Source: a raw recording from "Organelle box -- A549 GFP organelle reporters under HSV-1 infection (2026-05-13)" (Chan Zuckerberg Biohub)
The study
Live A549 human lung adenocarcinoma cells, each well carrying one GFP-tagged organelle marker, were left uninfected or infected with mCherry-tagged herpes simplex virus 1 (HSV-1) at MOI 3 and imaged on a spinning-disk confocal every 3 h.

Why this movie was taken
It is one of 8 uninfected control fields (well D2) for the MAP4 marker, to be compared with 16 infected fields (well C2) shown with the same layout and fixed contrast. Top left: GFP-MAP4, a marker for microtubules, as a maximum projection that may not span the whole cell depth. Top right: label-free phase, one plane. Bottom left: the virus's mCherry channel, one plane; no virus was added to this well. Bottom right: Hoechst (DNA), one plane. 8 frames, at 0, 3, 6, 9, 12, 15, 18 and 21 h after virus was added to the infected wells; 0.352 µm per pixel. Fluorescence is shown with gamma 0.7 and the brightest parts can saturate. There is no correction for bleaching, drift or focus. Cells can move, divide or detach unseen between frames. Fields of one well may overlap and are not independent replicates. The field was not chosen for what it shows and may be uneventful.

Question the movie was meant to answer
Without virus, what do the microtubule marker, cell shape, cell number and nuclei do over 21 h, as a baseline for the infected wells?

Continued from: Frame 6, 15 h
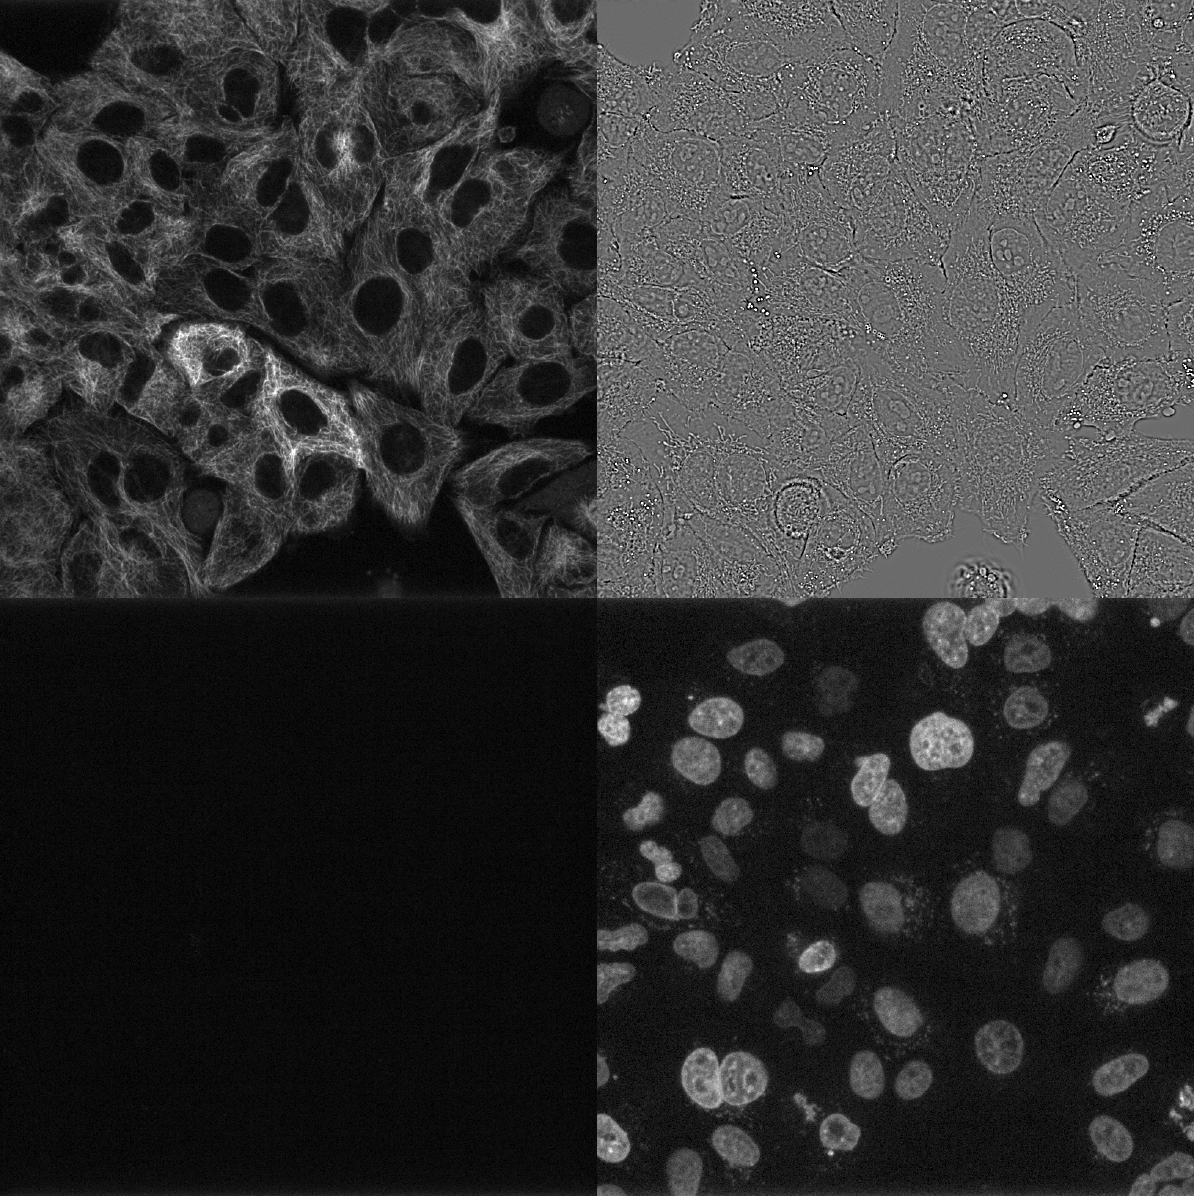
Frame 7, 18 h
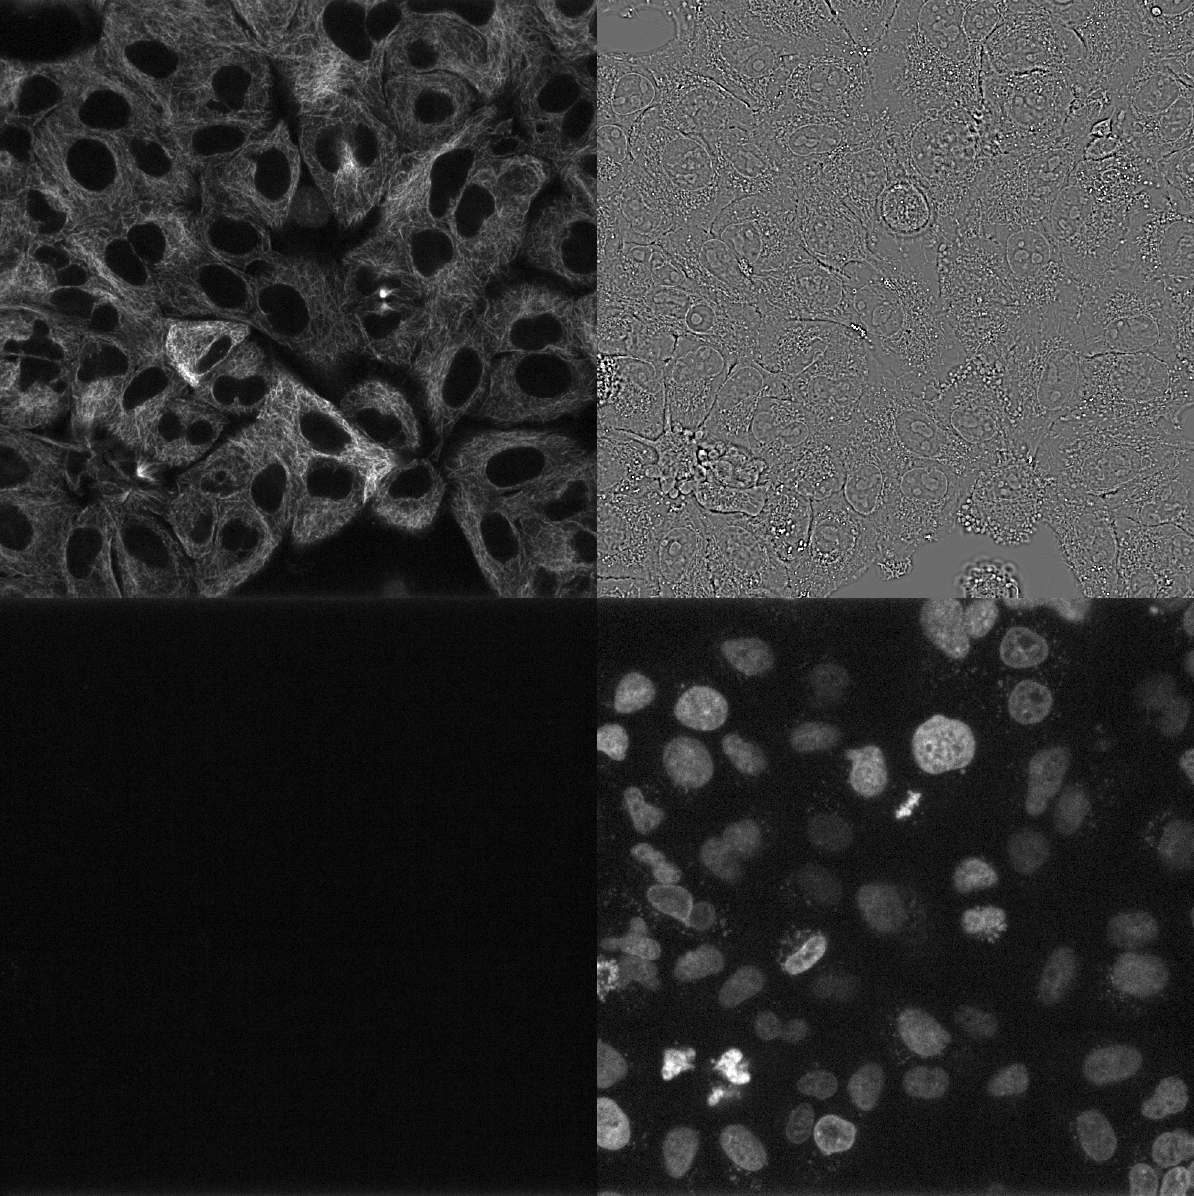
Division dominates this interval, and one division looks abnormal. In the central island, a large oval nucleus has become two granular daughters, with paired bright MAP4 foci between them, the best view yet of bundles flanking a midbody in late cytokinesis. One of two touching nuclei above is now a condensed metaphase plate in a rounded cell, where MAP4 is dim with faint spindle-like streaks. Both rounded cells in mitosis at 15 h have probably left small paired daughters, and the fan-shaped cell at the open edge has apparently divided too.

In the lower-left island, the large cell with two touching nuclei now holds three separate masses of condensed chromatin. Together they keep at least about nine-tenths of the Hoechst signal its two nuclei had at 15 h. Phase shows a retracted, blebbing body with strands, and its MAP4 array is reduced apart from a bright tuft beside the chromatin. Three poles pulling chromosomes apart, a tripolar anaphase or telophase, fits best; in other work tetraploid cells often divide this way (PMC3208627), and rounding mitotic cells leave retraction fibres (PMC9106588). Apoptosis can't be excluded from this frame alone.

The brightest nucleus still hasn't condensed, so its persistent MAP4 focus is more likely microtubules gathered over a nuclear groove than prophase. A dark granular body with speckled Hoechst at the left edge may be a dying cell or debris. mCherry stays essentially empty.

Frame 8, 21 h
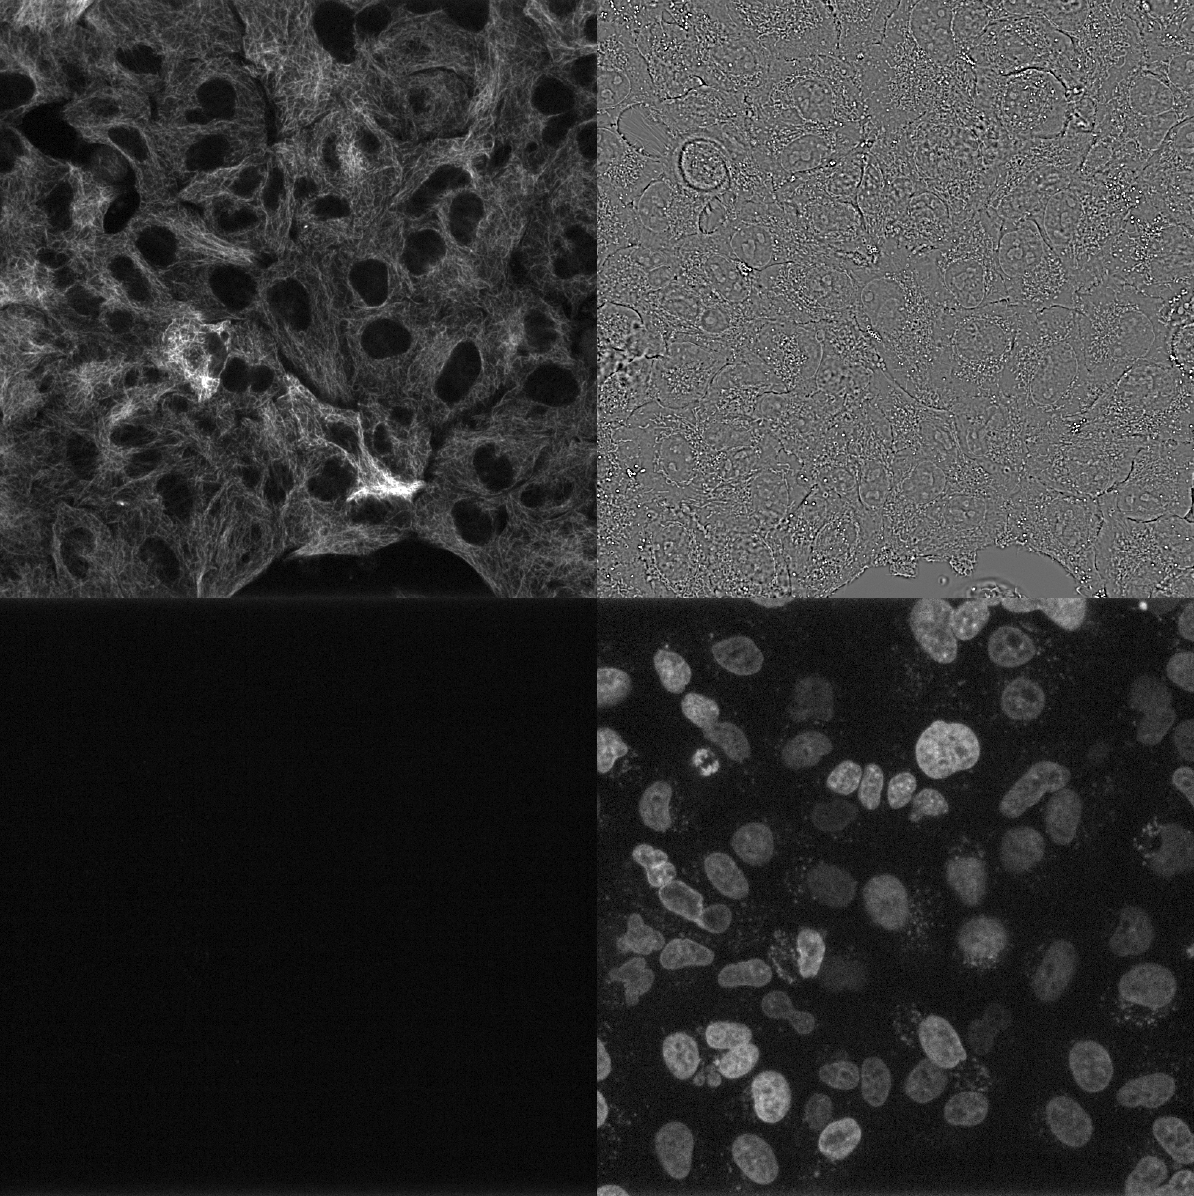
Cells that were dividing at 18 h have largely returned to interphase, and their progeny have knitted the islands into a nearly continuous sheet with only about 1% of the field still bare. Where one cell held a metaphase plate beside a granular nucleus, four small nuclei now lie in a row, so both neighbours probably divided. The central midbody pair has lost its MAP4 foci and its nuclei are smoother, consistent with completed abscission. A newly rounded cell in the upper left has condensed, ring-like chromatin, fitting prometaphase or a plate seen end-on, with dim MAP4 and faint streaks that may be its spindle.

In the lower left, smooth, decondensed nuclei replace the three chromatin clumps: at least three nuclei, two of them touching, cluster around small satellites. The cell therefore left mitosis rather than dying, probably after a multipolar division that stranded some chromosomes in micronuclei. In the left island, daughter nuclei that were lobed at 15 h are still lobed, so crowding or segregation errors, rather than brief post-mitotic reshaping, may hold that form.

MAP4 filaments fill former gaps; blurred nuclear outlines may reflect crowding or focal depth. One bright-MAP4 cell has compacted into a dense band, while MAP4 still gathers over the uncondensed brightest nucleus. With mCherry still empty, this baseline includes growth, crowding and occasional faulty division.

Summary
These A549 cells behave as a proliferating, motile epithelium whose microtubules are remodelled as cells spread, crowd and divide. At 0 h, separate islands of interphase cells hold filamentous MAP4 arrays that curve around their nuclei, and about a quarter of the field is bare. Cells migrate together and flatten, with thin lamellae closing gaps ahead of the dense, MAP4-rich microtubules; bare substrate falls to about 14% at 6 h, 3% at 15 h and 1% at 21 h. A probable late mitosis and a MAP4 aster over a nucleus appear at 6 h, divisions are clear from 9 h and frequent from 12 to 21 h. Many dividing cells round up and condense their chromatin, then return as small paired daughters that spread and rebuild filamentous arrays. Paired MAP4 foci between daughters at 12 and 18 h probably flank midbodies, and their later loss fits abscission. By eye, nuclei in the field rise from the mid-forties to about eighty, through division and some migration into view. A large lower-left cell with two touching nuclei split its chromatin into three masses at 18 h and probably divided abnormally. The mCherry channel stays essentially empty throughout.

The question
This movie answers the question partly. For this field the direction is clear: without virus, MAP4 stays filamentous in interphase (0–21 h), cells flatten and fill the gaps, and nuclei increase. Most nuclei are smooth ovals, but some left-island daughters stay lobed from 15 to 21 h. Transient rounding with condensed chromatin (9–21 h) and dim MAP4 (15–21 h) is mitotic, so these features alone should not be scored as infection. Lobed or rim-bright nuclei, small satellites and bright MAP4 clusters also occur without virus. Cell death is not established: granular bodies at the lower edge (from 9 h) and left edge (18 h) may be dying cells or debris. Exact division and death rates stay unknown because 3 h gaps hide events, cells cross the borders, and crowding blurs outlines. One field cannot show well-to-well variation or the infected difference.

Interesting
1. The cell with the brightest, largest nucleus never visibly divides while neighbours do. MAP4 gathers over its probable nuclear groove briefly at 9 h and strongly from 15 to 21 h, whereas the nuclei with a MAP4 star at 6 h and a bar at 9 h were each replaced by a pair in the next frame. It may be polyploid or arrested. Its persistence is fairly certain, the cause is not. Test with calibrated DNA content, EdU, FUCCI and centrosome labelling.

2. A lower-left cell with two touching nuclei from 0 h has three condensed chromatin masses at 18 h, with most of its Hoechst signal kept, then at least three nuclei with satellites at 21 h. A binucleate cell may have undergone multipolar mitosis, possibly through extra centrosomes, as tetraploid cells do in other work (PMC3208627). I am moderately confident, though overlapping neighbours could mislead. Test with 5-minute imaging of H2B and centrin, and compare without Hoechst illumination, which could itself damage DNA.

3. Rounded mitotic cells show dim MAP4 with at most faint spindle streaks (15, 18 and 21 h), yet a flat mitotic cell at the right edge at 15 h has a bright aster. In another control field of this well, some less rounded dividing cells also show labelled spindles. Limited projection depth therefore explains the dimming better than loss of MAP4 from mitotic microtubules, though weaker binding may add to it. Test with full-depth stacks and tubulin co-labelling.

